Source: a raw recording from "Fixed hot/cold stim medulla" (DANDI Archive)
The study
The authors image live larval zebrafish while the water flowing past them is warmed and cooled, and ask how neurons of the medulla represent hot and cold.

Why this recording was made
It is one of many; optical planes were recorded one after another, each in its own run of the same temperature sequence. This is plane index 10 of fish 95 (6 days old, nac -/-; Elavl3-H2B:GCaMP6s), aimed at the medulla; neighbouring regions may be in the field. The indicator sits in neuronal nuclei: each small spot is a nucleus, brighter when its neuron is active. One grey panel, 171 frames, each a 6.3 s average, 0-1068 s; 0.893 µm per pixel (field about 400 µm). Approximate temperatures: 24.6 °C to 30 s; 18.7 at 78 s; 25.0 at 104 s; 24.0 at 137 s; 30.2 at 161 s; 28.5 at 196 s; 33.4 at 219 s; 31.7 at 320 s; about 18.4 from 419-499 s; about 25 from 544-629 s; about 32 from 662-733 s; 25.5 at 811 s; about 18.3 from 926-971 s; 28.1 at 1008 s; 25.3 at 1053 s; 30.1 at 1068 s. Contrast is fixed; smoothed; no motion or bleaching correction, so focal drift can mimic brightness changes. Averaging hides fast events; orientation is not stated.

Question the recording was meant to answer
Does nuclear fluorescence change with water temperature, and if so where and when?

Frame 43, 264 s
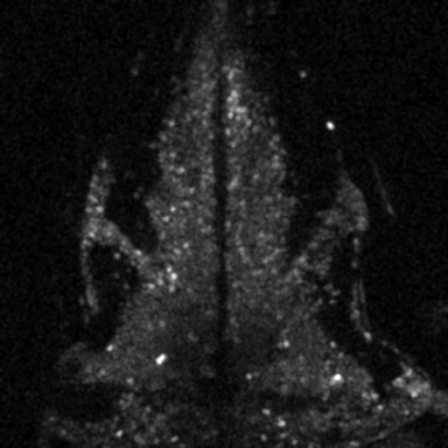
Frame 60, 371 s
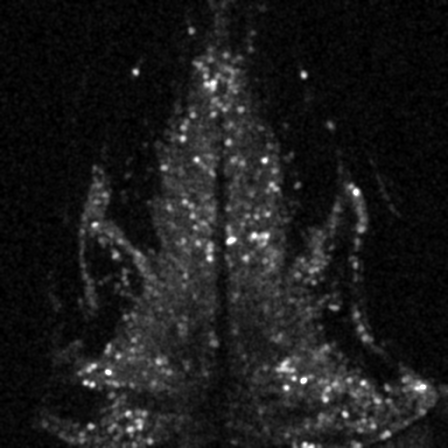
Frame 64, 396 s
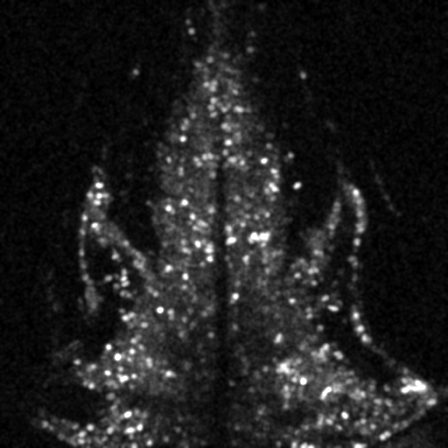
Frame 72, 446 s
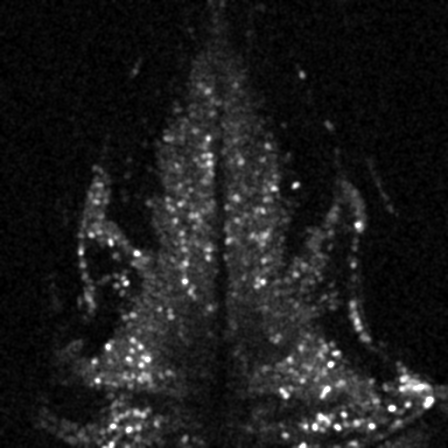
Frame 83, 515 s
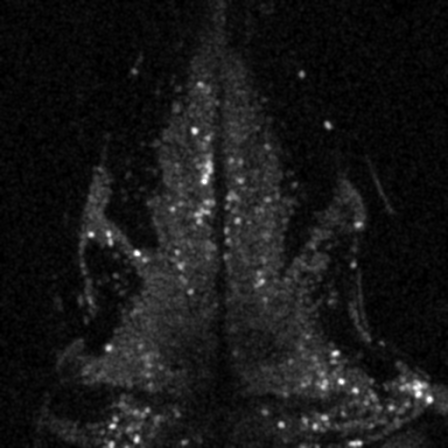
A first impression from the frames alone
A few rostral flank neurons appear to stay on through both warm holds, as warm-level reporters would. Seen by eye in the contact sheets: the doublet is conspicuous at 214, 239, 264, 270, 302 and 333 s, weak by 364 s and not evident through the cold hold. It is conspicuous again at apparently the same position at 697, 722, 729, 760 and 792 s. The cluster-side nucleus is bright at 264-270 s and 697-760 s. The notes describe warming mainly as brief bursts, so sustained warm cells would be a separate and much rarer class. Inference: they carry warm level or a slow warm state. The main threat is focal drift, because a lone cell outside the brain is bright in nearly the same periods. That lone cell is also visible at 25 s and bright at 666 s, when the doublet is not obvious, so a shared plane may not explain everything.

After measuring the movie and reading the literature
Two hindbrain neurons stay on through lasting warmth
In one young zebrafish, two touching neurons at the front of the hindbrain field switched on slowly in both long periods near 32 °C, stayed on throughout and went dark on cooling, which focus drift does not explain; the slow version of this response was not found in the two other fish examined.

First, what could not be tested or came out against a wide claim. The slow response was not found in the other two fish (0 of 20 candidate peaks). No movement record is available, and the run has only two strong warm periods, both long, so temperature threshold, duration and a heat-driven state of arousal cannot be separated. A left-right pair is only suggested: a nucleus near the mirror position correlates 0.95 with the doublet, but fails the strict test.

What is seen is firm. Two touching nuclei near the rostral end of the hindbrain field are near background in the cold, at 25 °C and during short mild warming, and are strongly bright in 2 of 2 warm holds. The nucleus on the other side is active in both but irregular, and does not belong in the same class.

The first reader rightly feared focal drift. An unrelated ganglion changes shape with focus, and that index follows temperature at r=0.60. Yet the same focal positions recur in cooler water, and there both nuclei are dark: 94-150 units above 31 °C against 2-8 below 29 °C for A. Drift may still shape part of the late climb and the last brightening of B.

The pair does not simply report present warmth. In the second hold A climbs from about 44 to 103 units while the water is flat at 32 °C, before any clear focus change. A threshold with a lag, set on the first half, predicts the second at R2 0.82 (A) and 0.79 (B), against 0.02 and 0.30 for level; for B, a lag without a threshold does nearly as well, 0.73. A plane-5 cell follows warmth at once, so delayed heating or the indicator is an unlikely cause. Frame averaging is 6.3 s, too short to create the lag. Slight clipping (9% of A's pixels in the first hold) flattens the top only.

Sustained warm cells as such are common here: 46 candidate peaks in plane 5. The slow subset is small, 8 of 87 peaks, all in this fish; one, in plane 12, lies a few pixels from the doublet's expected place and may be the same neuron.

The source paper was not available and the record is silent. The nearest opened work concerns the rat parabrachial nucleus. What is left as new is one slow, sustained pair in one fish; its cause, region and function are untested. A long 29-30 °C hold and a brief 33 °C pulse, with tail recording, would decide.

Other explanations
Focal drift: large in this recording (index correlates 0.60 with temperature), but r=0.13 with A and -0.06 with B. At matched index, above 31 vs below 29 °C: A 148 vs 1.6, 150 vs 7.6, 94 vs 1.8; B 69 vs -5, 75 vs -1, 58 vs -1. Some bins are small (3 frames), and the index comes from a ganglion, not the cell's own depth. As main cause: 0.04. It may shape part of the late climb, B's late peak and the cold silence.
Plain warm-level reporter (the first reader's reading): rejected for the pair, 0.02 and 0.30 out of sample; it fits plane-5 cell p5a (instant threshold 0.87). Partial role: 0.15.
Lagged level without a threshold: poor for A (0.44), nearly equal for B (0.73 vs 0.79). 0.2.
Warming rate with slow decay: R2 0.10-0.11. 0.02.
Slow heat-triggered arousal, stress or motor state: same trace shape, not tested. 0.3, overlapping with the lead description.
Direct optical effect of temperature: ring stays about 20-50 while the cells change several-fold. 0.01.
Display, averaging or excerpting: 6.3 s averaging cannot create a 40 s lag, but hides whether the rise is a series of bursts; clipping flattens A's first plateau slightly; smoothing merges A and B in part, so they are not fully independent; a single plane cannot exclude small local tissue shifts.

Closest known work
PMC5503995 (opened in passages), nearest opened: rat lateral parabrachial nucleus transmits skin warm and cool signals needed for thermoregulatory behaviour. Same: a brainstem station for environmental temperature. Differs: rat inactivation study, and the passages read show no single-cell slow warm traces. Left as new: slow, sustained single-nucleus warm responses in one larval zebrafish.
PMC7935488 (not opened): warm-activated parabrachial neurons in mice.
PMC11802458 (not opened): mouse preoptic neurons that increase activity over heat acclimation; slower, other region.
PMC13121368 (opened): only cites preoptic homeostatic navigation in zebrafish.
PMC11471146 (opened): rearing temperature; no match for the terms searched.
From memory, unchecked leads: zebrafish heat studies by Haesemeyer and colleagues describing fast and slow heat-ON cells, and Palieri et al. on a temperature circuit. Three ids guessed from memory could not be opened.

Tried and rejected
Focus as the main explanation: rejected.
'Separate and much rarer class' of sustained warm cells: not supported for sustained cells in general; 11 candidate peaks in the main plane, 46 in plane 5 of the same fish, 17 in fish 94. The slow subclass is rare, 8 of 87. Peaks are pixels, not curated cells; one nucleus may give two peaks, and the same neuron may appear in two planes.
Cluster-side nucleus as the same class: rejected, lagged threshold predicts the second half at -0.09.
My own earlier claims, narrowed: a bilateral pair (mirror peaks fail the strict test), and repetition in all five movies; the looser template match gave 5, 3, 24, 5, 17 peaks against null maxima 3, 1, 3, 1, 5, but the strict test found none in other fish. That template also accepts fast cells.
In-movie time-course template picks 8 peaks in the main movie, null maximum 2, including the lone outside cell, so template likeness alone is not specific to brain neurons.
First local registration crashed; repeated in a check with modest correlations (best 0.59), so identity between planes stays open.

